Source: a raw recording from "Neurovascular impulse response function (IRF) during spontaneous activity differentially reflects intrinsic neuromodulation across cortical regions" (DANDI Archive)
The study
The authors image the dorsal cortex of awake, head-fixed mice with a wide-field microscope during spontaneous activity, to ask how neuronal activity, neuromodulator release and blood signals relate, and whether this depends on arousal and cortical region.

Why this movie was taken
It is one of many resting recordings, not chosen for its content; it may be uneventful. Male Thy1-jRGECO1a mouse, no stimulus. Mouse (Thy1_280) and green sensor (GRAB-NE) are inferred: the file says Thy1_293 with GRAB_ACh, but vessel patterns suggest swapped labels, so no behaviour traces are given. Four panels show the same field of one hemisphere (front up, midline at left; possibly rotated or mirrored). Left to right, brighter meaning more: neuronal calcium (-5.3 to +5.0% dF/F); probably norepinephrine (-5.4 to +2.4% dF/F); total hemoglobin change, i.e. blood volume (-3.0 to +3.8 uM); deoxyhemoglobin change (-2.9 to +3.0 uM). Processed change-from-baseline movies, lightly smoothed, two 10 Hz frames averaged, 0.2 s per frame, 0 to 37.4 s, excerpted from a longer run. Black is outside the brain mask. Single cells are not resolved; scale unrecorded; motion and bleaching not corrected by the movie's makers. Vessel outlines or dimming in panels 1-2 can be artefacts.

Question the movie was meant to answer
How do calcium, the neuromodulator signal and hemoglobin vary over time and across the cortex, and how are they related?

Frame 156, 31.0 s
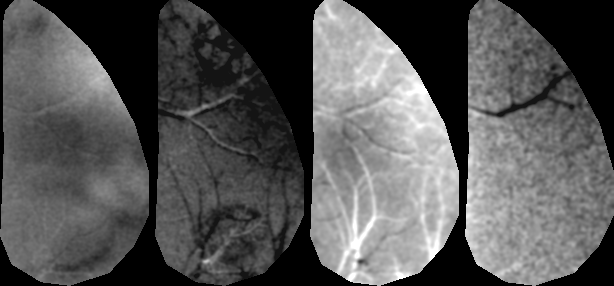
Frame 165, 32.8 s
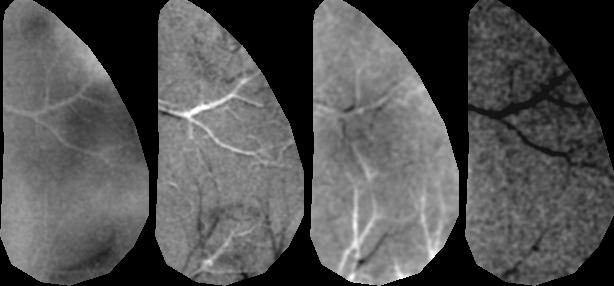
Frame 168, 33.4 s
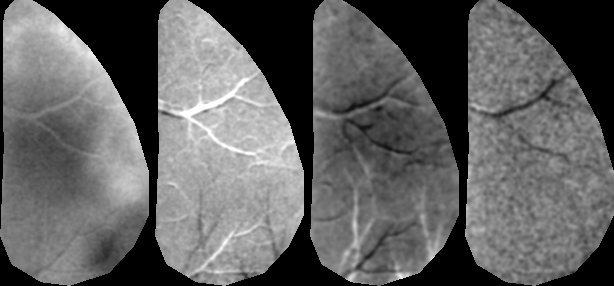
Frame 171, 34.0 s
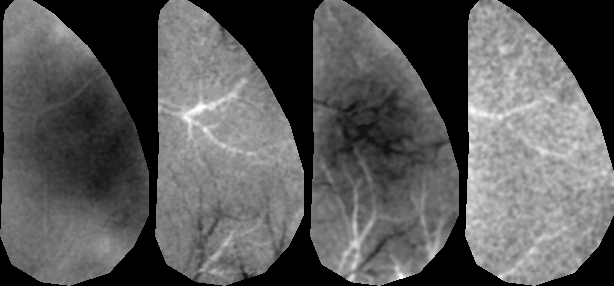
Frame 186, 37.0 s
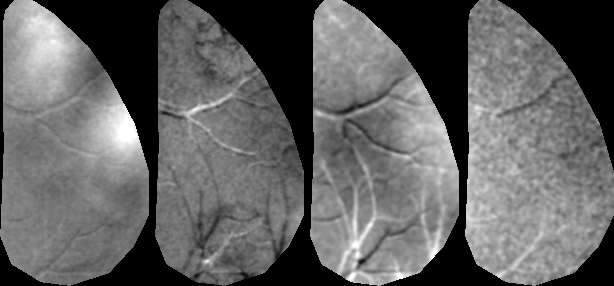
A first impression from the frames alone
A front of neuronal silence moves from medial to lateral cortex within about 0.4 s, recovering behind itself. Seen: after frontal and lateral firing at 33.4 s, central-medial calcium drops deepest at 33.6 s. It becomes a crescent farther out at 33.8 s as its origin partly recovers, then merges with a separate lateral quiet zone by 34.0 s. Established: slow waves can travel across cortex, and jRGECO1a decay smears the end of firing. Inference: a travelling down-state in quiet or drowsy wakefulness. The merger means two stationary troughs with different timing could imitate part of the motion.

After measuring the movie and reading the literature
Brief calcium dip shifts outward across mouse cortex
In one event in one awake mouse, a dip in cortical calcium signal was deepest near the midline and about 0.35 seconds later at the side, but two fixed zones dipping in turn reproduce the apparent movement, and scrambled data produce a similar one in about three clips of ten.

The tests that would establish a down-state (LFP or spiking, pupil, unaveraged 10 Hz frames, the full run) cannot be run here, and the tests of travel that can be run mostly came out against it.

The first reader did see something real, once in one mouse. At 33.4-33.6 s calcium was high along the frontal and lateral rim while a round medial zone was low. At 33.8 s the low region was a crescent beside a separate lateral dark patch; by 34.0 s they had merged, and at 34.2 s the lowest signal was lateral. The dip is several percent against pixel noise near 0.3%.

The timing looks like two zones. Columns from 21 to 57 px reached minimum together near frame 169.4, and those from 105 to 129 px near 171.1; only the strip between is graded. Two fixed maps with separate time courses fit with R2 0.94 and regenerate both the moving centroid and the graded strip. After hemoglobin regression the strip becomes a jump and the medial dip halves. Averaging two 10 Hz frames per displayed frame could itself blend two sequential dips into a crescent. Against this reading, a moving patch fits better at frame 170, the middle strip is deeper then than two fixed Gaussians predict, and the fixed maps do not reproduce the flat medial plateau. A true spreading edge is therefore not excluded.

It is not a detectable tendency. As large a medial-to-lateral sweep occurs in 59 of 200 surrogates that keep the movie's spatial modes and spectra. Across the main and five other movies, from four mice, medial-to-lateral counts never exceed surrogates; the one marginal result, all directions in rec_16124026 (p 0.05 among 12 tests), ran mostly the other way. The movie-wide medial-lateral correlation peaks at zero lag. At 37 s per clip, power is modest.

'Silence' is untested: dF/F is relative, medial recovery is partial, and a low patch lay outside the supposed origin at frame 167, with dips recurring at 175 and 178. The green signal rose just before, but follows hemoglobin too closely to be read as norepinephrine. Sensor decay explains part of the lag at most.

Local waves in awake mouse cortex are published from voltage imaging (PMC10015011), and a medial source is a principal mode under anaesthesia (PMC8055070). The source paper could not be opened; its abstract does not address waves. I conclude that this is an ordinary sequence of two regional calcium decreases. Cause and mechanism are untested.

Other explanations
1) Truly travelling outward trough or local 'source' wave (about 18%). For: crescent, graded timing over x = 57-105, better moving fit at frame 170, survival of the centroid path after hemoglobin regression; local waves are published in awake mice. Against: fixed maps reproduce path and timing; 59/200 surrogates; band timing becomes a jump after hemoglobin regression. 2) Drowsy down-state (about 5%). Needs LFP or spiking and pupil: cannot be run. The green signal made its largest 0.8 s rise of the clip just before, ending at frame 168 (+2.9%), which if norepinephrine argues against drowsiness; but that panel correlates -0.76 with total hemoglobin and the residual peak is 1.0% (SD 0.5), so I do not rely on it. 3) Hemoglobin or motion artefact creating the shift (about 5%). The blood-volume dip is central and stationary; regression leaves the shift but halves the medial dip, so blood may contribute medially. 4) Sensor decay: contributes at most part of the lag. Averaging: each frame merges two 10 Hz frames (and smoothing was applied), so two sequential dips within 0.4 s can blend into a crescent or graded rim; this could have produced the look of travel, though not the medial and lateral dips themselves. Choosing a 37 s excerpt and one event inflates its apparent specialness.

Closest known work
Nearest, opened (passages): PMC10015011, voltage imaging in awake mice: plane and standing waves, and local sources, sinks and saddles with speeds peaking near 3 mm/s. Same: brief local spatial patterns in awake dorsal cortex. Differs: voltage, phase-based, not calcium troughs. Left as new: nothing established; only one calcium-trough example. PMC8055070 (passages): anaesthetised mice; second principal mode is a source located medially halfway front to back. Same geometry; differs in state and signal. PMC5401891 (passages): slow-wave motifs from anaesthesia to waking; notes slow waves and silent/active alternation in resting wakefulness. Differs: depolarising events, voltage. PMC8632658 (not opened; abstract): platform for awake propagating waves in barrel cortex with LFP.

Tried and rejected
First patch tracker missed this event as a trough, so its nulls do not count; its one near-signal was other2 troughs (8 against 4.8, p 0.077), mostly lateral-to-medial. The lowest-15% detector recovers the event. SVD rank was dropped because a sinusoidal wave is also rank two. Conversion to mm/s rejected, scale unrecorded; apparent speed 190-265 px/s. Medial-trough-triggered lags: 12 troughs, lateral lags -2 to +3 frames, no consistent sign. A check returned nothing; rerun as a check. Not possible here: unaveraged 10 Hz frames, full run, LFP, pupil.

